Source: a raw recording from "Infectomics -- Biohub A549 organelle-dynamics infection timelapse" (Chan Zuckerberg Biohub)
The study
The archive films live A549 human lung adenocarcinoma cells carrying fluorescent organelle reporters, in 3D over time, on Mantis, a combined label-free and light-sheet microscope. Its general description lists uninfected, Zika-infected and Dengue-infected cells; with this marker, the record lists nine uninfected fields (well C3) and nine Dengue fields (MOI 5, well B4).

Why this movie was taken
It is one field of the uninfected control, with no virus or vehicle added, filmed for comparison with infected wells. Top panel: fluorescence, green = H2B (nucleus), magenta = CAAX (plasma membrane). Bottom panel: label-free phase of the same field, one plane. No channel reports infection. There are 44 frames, 27.9 min apart, from 4.5 to 24.5 h after the other wells were infected (taking the archive's 'hours post perturbation' as the first frame); 0.201 µm per pixel. Fluorescence is a projection that may not span the cells' whole depth, reduced in size, with gamma 0.7 and fixed contrast; the brightest parts can saturate. Bleaching, drift and focus were not corrected. Fields of one well may overlap. The recording was not chosen for what it shows and may be uneventful.

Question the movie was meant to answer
How do the nuclei, plasma membrane and overall form of uninfected A549 cells behave over about 20 h, as a baseline for infected wells?

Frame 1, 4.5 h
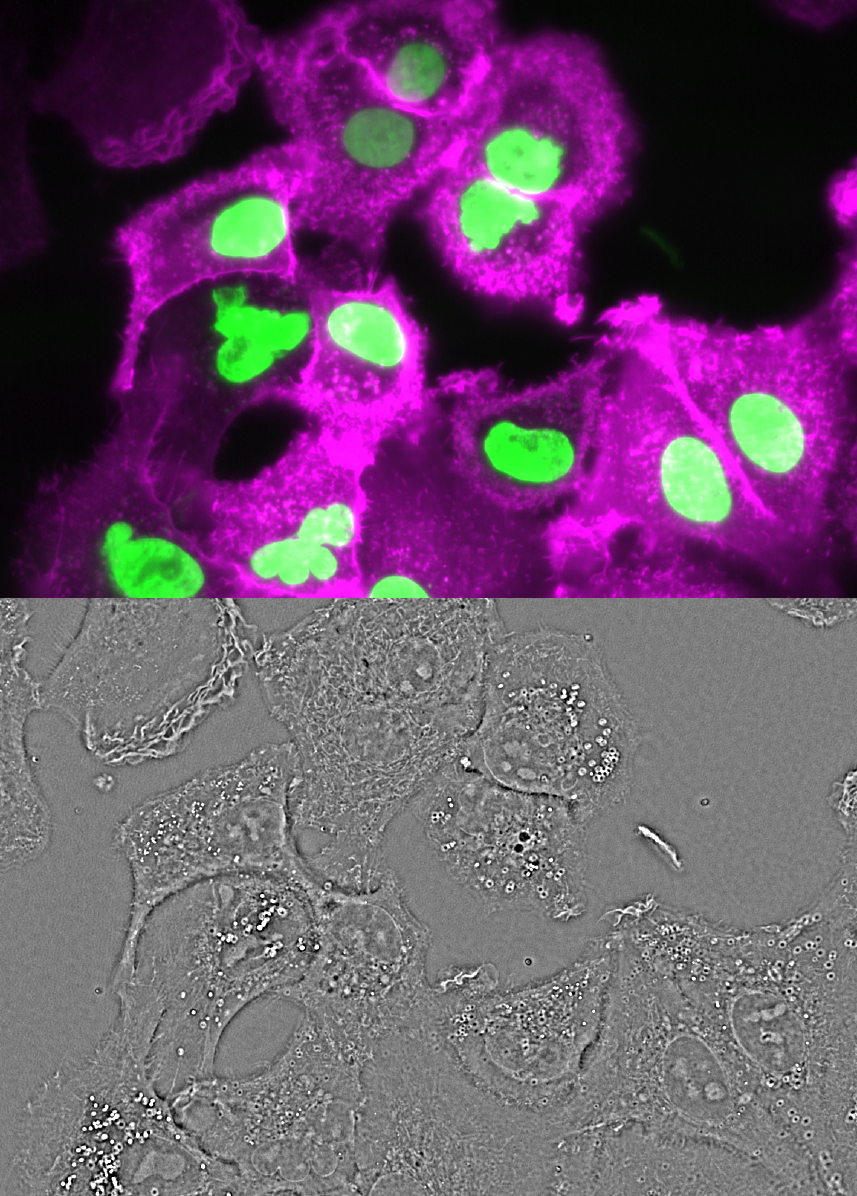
These are A549 cells, a lung adenocarcinoma line with some alveolar type II character, growing as a loose, unfinished epithelial sheet. H2B, built into nucleosomes, reports chromatin and nuclear shape; the lipid-anchored CAAX reporter marks plasma membrane and some internal membrane. Healthy A549 cells spread, crawl, exchange neighbours and divide roughly once a day, so about 20 h without virus should show how much motility, division and death the infected wells must be judged against.

The cells are now adherent and in interphase: chromatin is decondensed, nucleoli show in phase, and no mitotic figure is evident. Cells bordering the gaps have free edges, and one sparsely labelled cell carries a broad, folded ruffle typical of actin-driven protrusion. CAAX lines and puncta over the cell surfaces are probably microvilli, small folds and endosomes. Refractile perinuclear granules are probably lipid droplets or lamellar bodies, which phase cannot separate.

The baseline is not uniform. Reporter levels differ between cells, and several nuclei are lobed or ragged, one resembling a cluster of lobes. Earlier faulty divisions could explain this in a cancer line, as could mechanical deformation or reporter stress; infection cannot. Two cells with closely apposed nuclei share a CAAX-rich border and may be recent sisters, though their division was not filmed.

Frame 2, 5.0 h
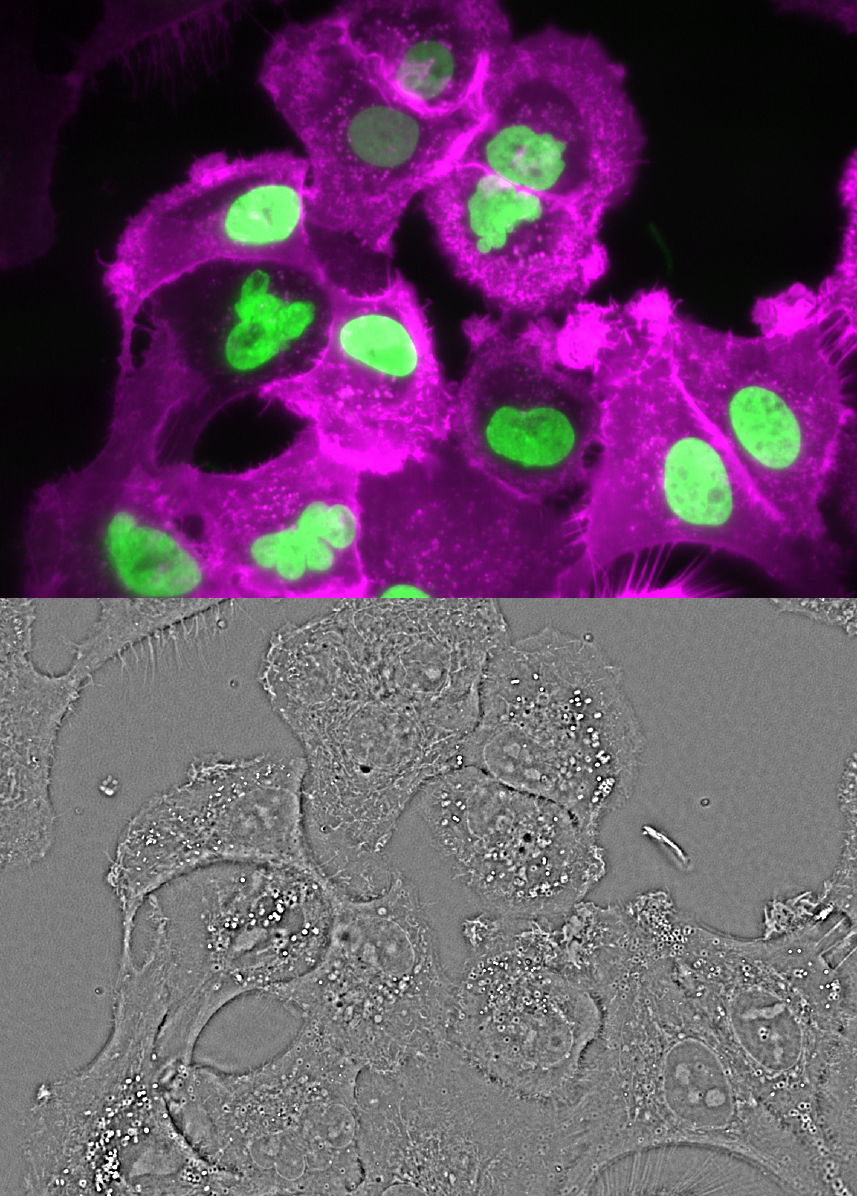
The free edges are remodelling quickly, so this uninfected sheet is motile, with protrusion and withdrawal both under way within half an hour. The sparsely labelled cell with the broad ruffle has pulled that lamella back, exposing bare substrate and leaving a margin fringed with fine strands, probably retraction fibres still held at old adhesions. Its folded membrane may therefore have been a poorly anchored edge lifting backward rather than productive advance. A second gap has opened below the sister-like pair on the right, apparently because the neighbour beneath it drew back too: straight CAAX-rich fibres fan from that neighbour's edge across the bare strip. New ruffles meanwhile crowd the pair's opposite, free edge. Rac-driven actin assembly and Rho/myosin contraction probably alternate here, though neither is labelled.

The nuclei hardly take part: the lobed and ragged ones keep their basic outlines and none condenses. That argues against a passing mitotic or apoptotic stage, although half an hour cannot show whether these shapes are permanent. The weaker H2B signal in several nuclei could be bleaching or focus, so it does not show chromatin loss.

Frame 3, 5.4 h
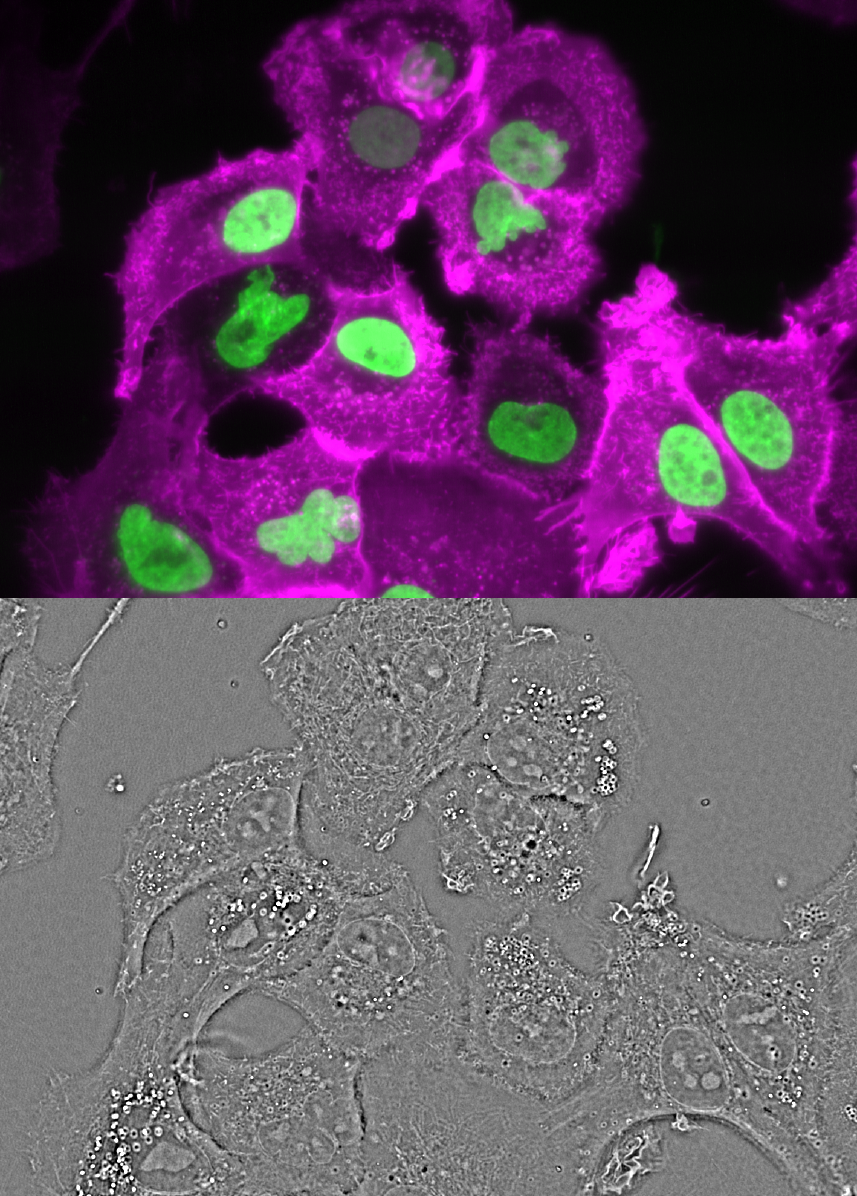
The sister-like pair is contracting at its base while building new membrane folds along its free edges, so retraction and ruffling occur together in the same cells. The lower gap has deepened toward the left partner's nucleus, and where fibres fringed it there is now a crumpled CAAX-rich sheet and a small bud, probably ruffles or withdrawn membrane rather than advancing lamella. At the opposite end the ruffles have gathered into a tip, and this cell has narrowed away from its notched-nucleus neighbour, leaving a gap at their upper contact. The partners still adhere, their shared border brighter and thicker, perhaps because they overlap or stand taller there.

The distant sparsely labelled cell has lost most of its fringe, leaving one long strand, which supports retraction fibres breaking or merging. The elongated cell at left has traded its side ruffle for a drawn-out tail.

Lobed and ragged nuclei persist with only modest reshaping, and none enters mitosis.

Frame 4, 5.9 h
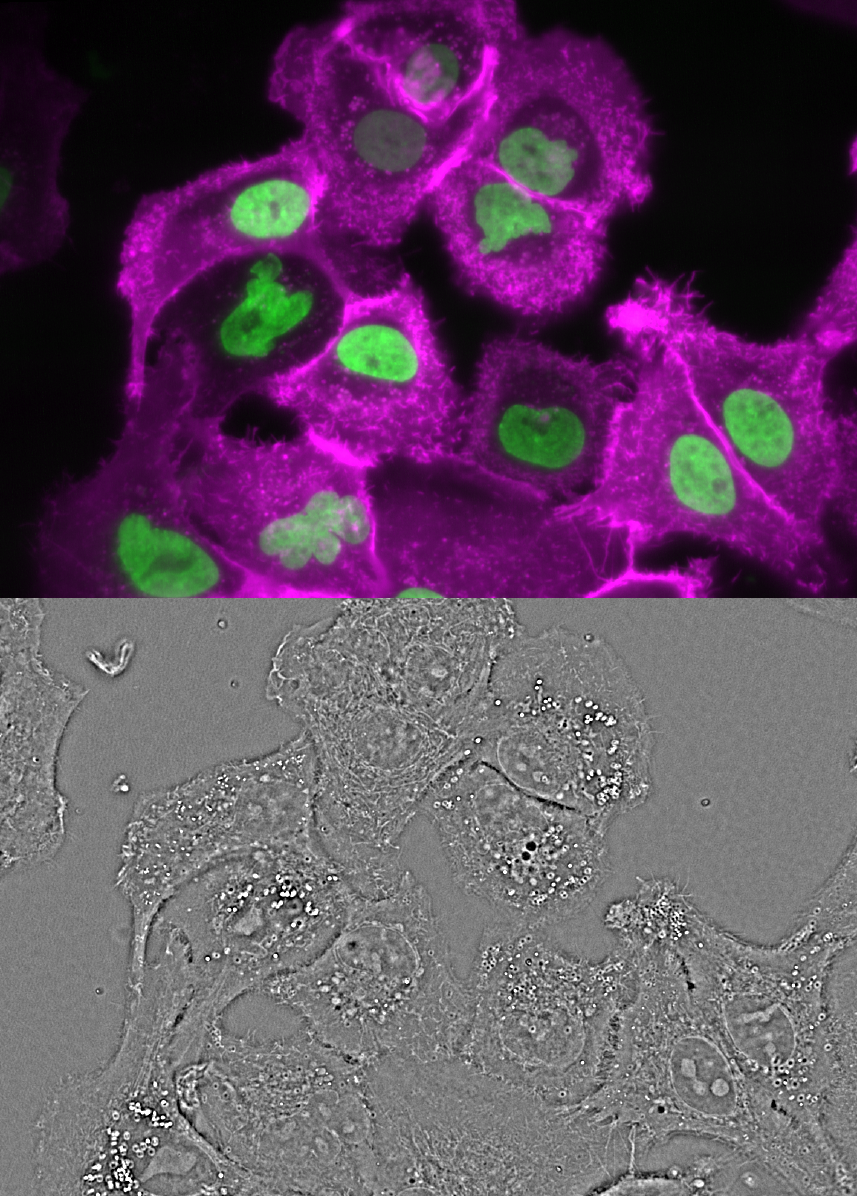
The sister-like pair has reversed its basal retraction: the left partner now spreads back over part of the lower gap, with straight strands at its lower-left margin. The neighbour beneath also returns, its smooth CAAX-rich front bowing into the gap and joined to the pair by a strand, so the gap is closing from both sides. The crumpled sheet and bud are gone; they may have been ruffles preceding re-advance, or been resorbed. At the opposite end, the ruffled tip has shortened into a compact CAAX-rich knob with filopodia-like spikes, while fine folds reach toward the notched-nucleus neighbour across their earlier gap.

The hole beside the cell with the clustered nuclear lobes is also narrowing as surrounding margins spread, with ruffling at its rim. Higher up, the lower ragged-nucleus cell has lost its ruffled corner and its thin bridge to the notched-nucleus cell, rounding its free edge. The distant cell has lost its remaining long strand.

These rapid reversals probably reflect local shifts between actin assembly, adhesion and contraction. The nuclei remain in interphase, their lobes and clefts largely preserved.

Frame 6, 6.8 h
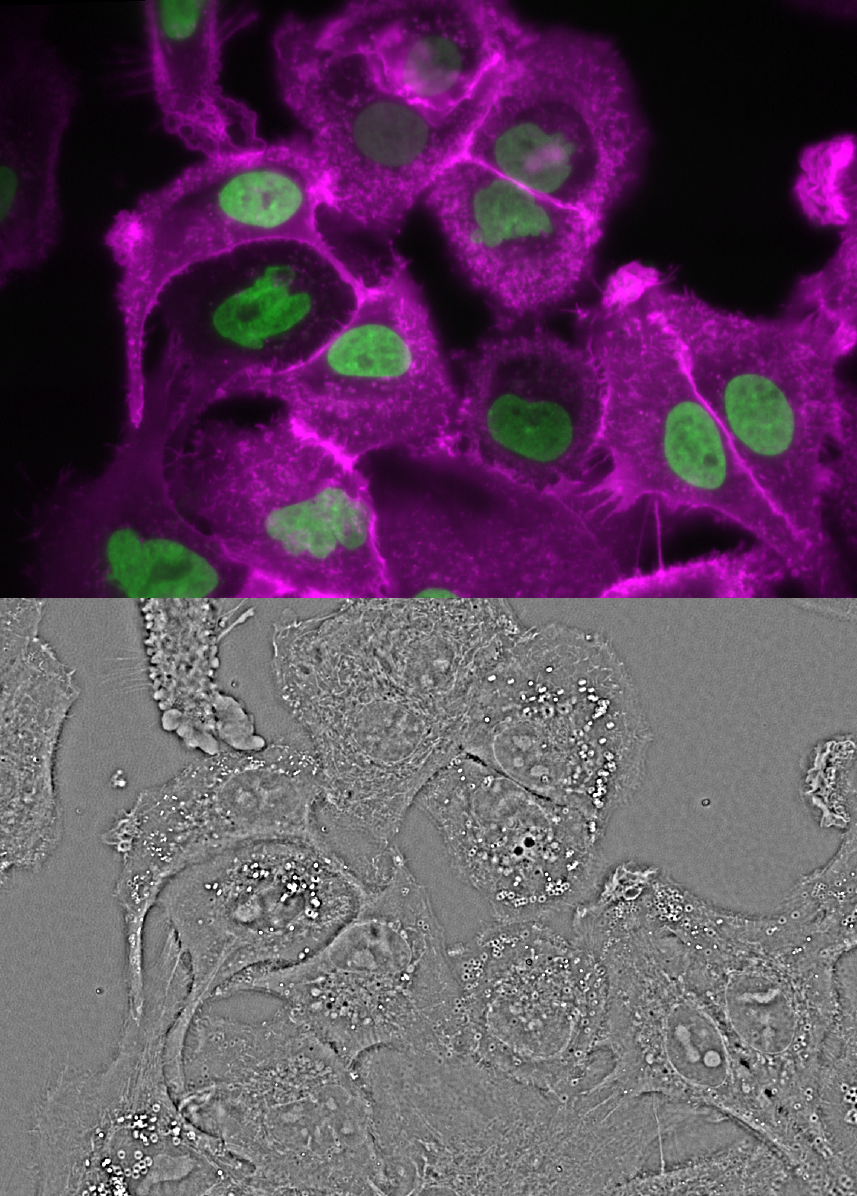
A motile cell has crawled in from above and its folded front has reached the upper margin of the elongated cell with the tail. It entered as a broad ruffling lamella, then its visible part narrowed as its nucleus came into view, leaving fine lateral strands that suggest retraction fibres. Rounded lobes at its front in phase could be thick ruffles or blebs. The elongated cell ruffled briefly along its facing margin, with the activity now at its left corner; that began before visible contact, so touch need not have triggered it.

In the sister-like pair, the left partner withdrew beside its notched-nucleus neighbour, exposing parallel strands, then spread back within about half an hour. Such quick recovery suggests retained adhesions guided the return, though none is labelled. The notched-nucleus cell has a rounder outline and a shallower notch, but its chromatin remains decondensed, so this is not evidence of mitotic entry. The lower-left nucleus is more deeply indented, possibly from mechanical deformation or rotation.

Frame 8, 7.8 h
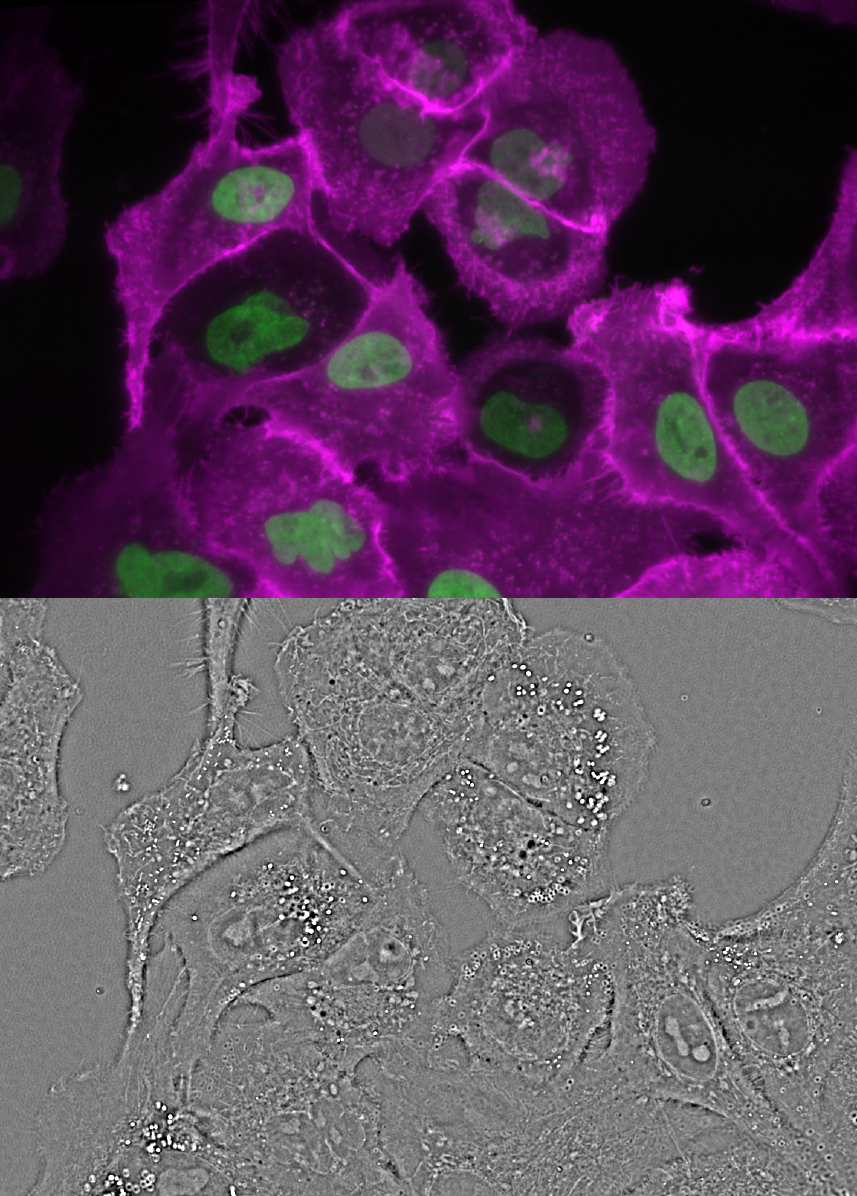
The incoming motile cell reversed after meeting the elongated cell. It first spread against that cell's upper margin, then its nucleus and most of its body withdrew out of view, leaving a narrow CAAX-rich tail with lateral retraction fibres and a knob at the contact. The elongated cell's margin is drawn to a point there, so the tail probably still adheres and pulls. This resembles contact inhibition of locomotion, though one encounter cannot exclude spontaneous repolarisation.

Elsewhere, contact is building. The neighbour to the right of the sister-like pair has turned its folded front into a smooth concave edge, probably under contractile tension, with a CAAX-rich border above the right partner's nucleus. The gap below the pair and the hole beside the lobed nucleus have both nearly closed as their margins spread.

CAAX patches now overlie several nuclei, perhaps endosomes or Golgi, although a focus shift could reveal them in many cells together. No nucleus enters mitosis, and the notch looks deeper again, suggesting reversible deformation or rotation.

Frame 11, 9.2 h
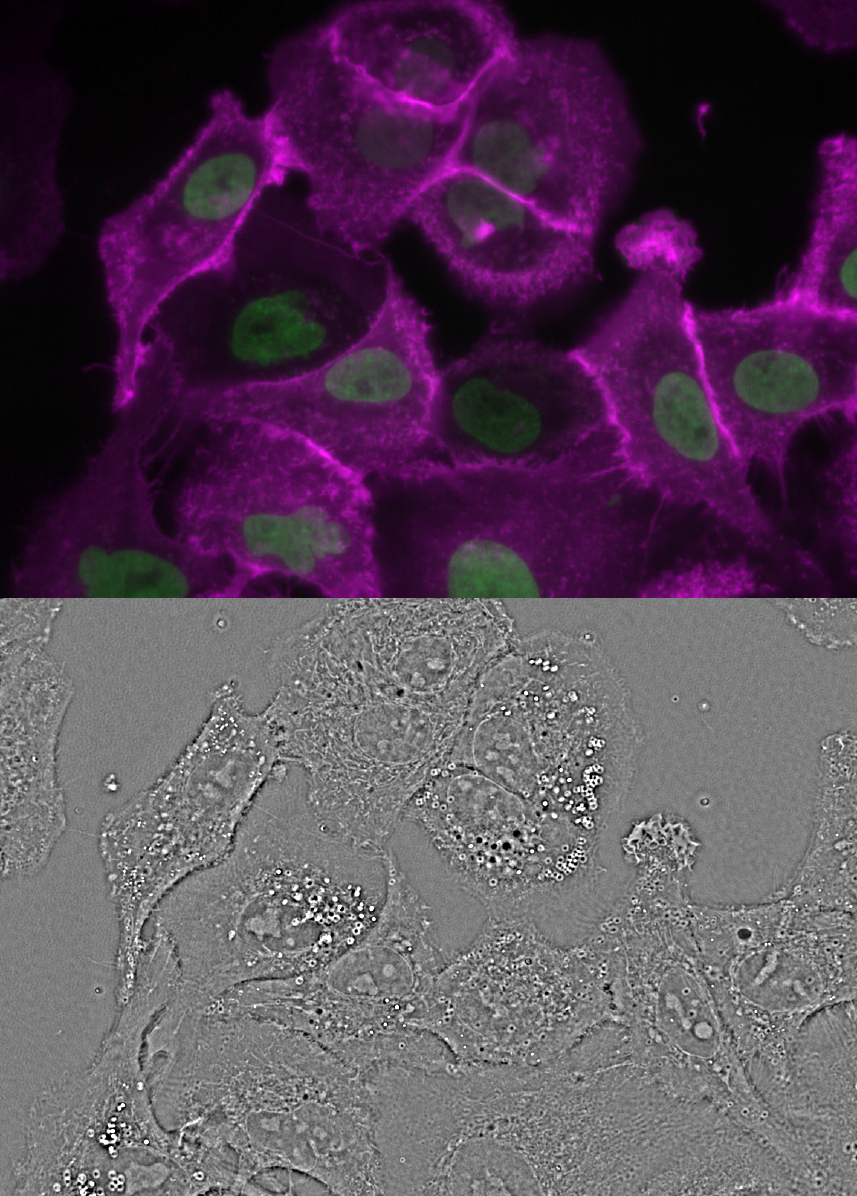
The left partner of the sister-like pair is concentrating its protrusion at one pole. Its two ruffled corners give way to a single CAAX-rich head, which narrows at 8.7 h and then flares on a neck into open space. Phase shows the same crumpled folds, more like a thick, weakly attached ruffle than a flat lamella.

The right partner ruffles along its free edge at 8.7 h and flattens by 9.2 h. A large round body appears near that ruffle and is dark in phase just inside the edge at the end, possibly a macropinosome. Below, the partners separate: fine slits open along their border at 8.2 h, fibres span a clear gap by 8.7 h, then it widens, while their upper border persists. The right partner's nucleus turns toward horizontal, probably with cytoskeletal pull.

The retreating cell's tail thins to a thread by 8.7 h and is gone by 9.2 h, so that contact has released. The cell with clustered nuclear lobes is also letting go along its left margin, where a fibre-spanned gap is open by 9.2 h. In the lower ragged-nucleus cell, juxtanuclear CAAX condenses into a compact spot, favouring Golgi or recycling endosomes there. Overall dimming suggests focus or bleaching; no nucleus enters mitosis.

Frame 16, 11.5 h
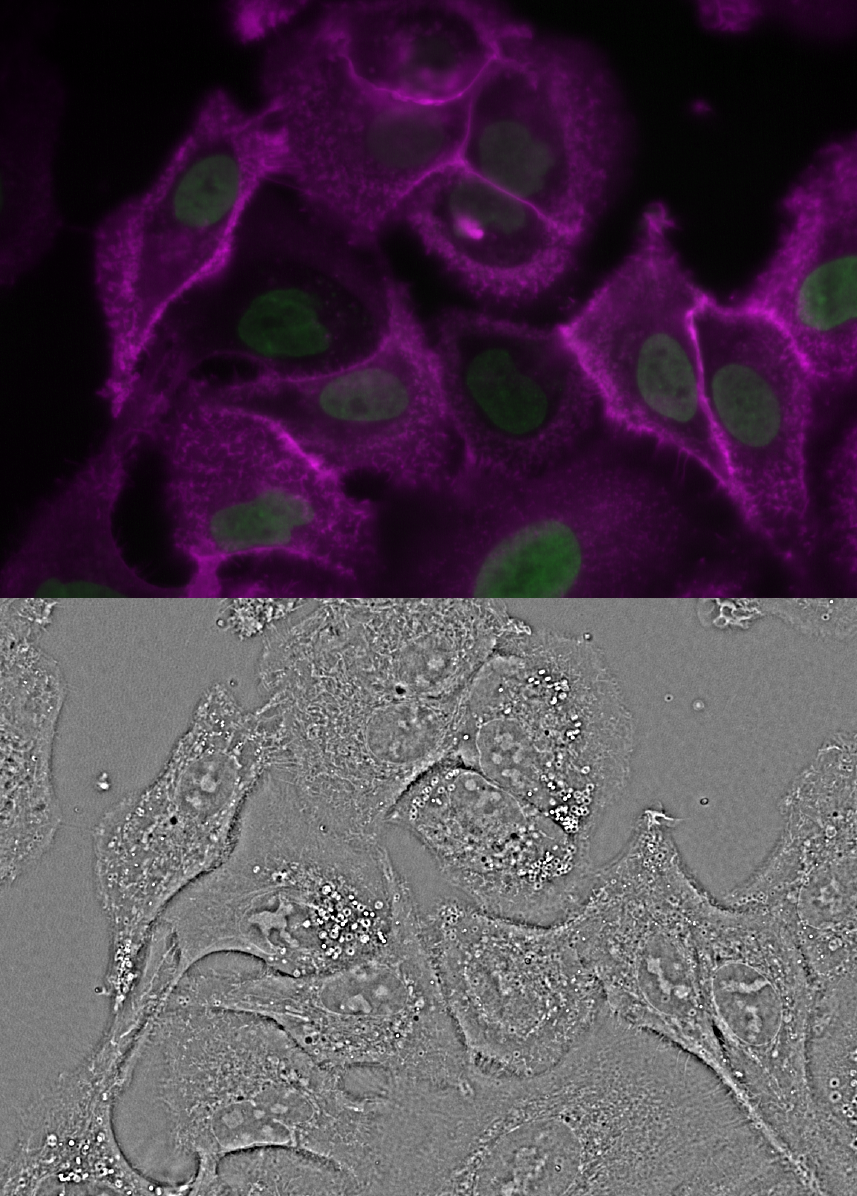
The sister-like pair has realigned instead of parting: by 11.5 h the shared CAAX-rich border runs down past both nuclei into a common taper, and the right partner's nucleus has turned steeply alongside its sister's. The separation noted at 9.2 h was therefore temporary. The left partner's head compacts, collapses into a broad ruffled margin by 10.1 h, then re-extends and thins to a pointed tip. Another ruffle beside the notched-nucleus neighbour flares at 11.0 h and smooths within half an hour. Such short-lived folds suggest protrusion is failing to anchor.

The gap beside the cell with clustered nuclear lobes, already open at 9.2 h, widens steadily from 9.6 h, its smooth concave rim suggesting contractile tension between adhesions. That nucleus becomes more compact, probably by deformation or rotation.

A refractile body with signal in the H2B channel touches the pair's free edge only at 10.1 h. It is probably drifting debris from a dead cell, since every nearby nucleus stays intact. The compact juxtanuclear CAAX spot persists, supporting a stable organelle; no nucleus enters mitosis.

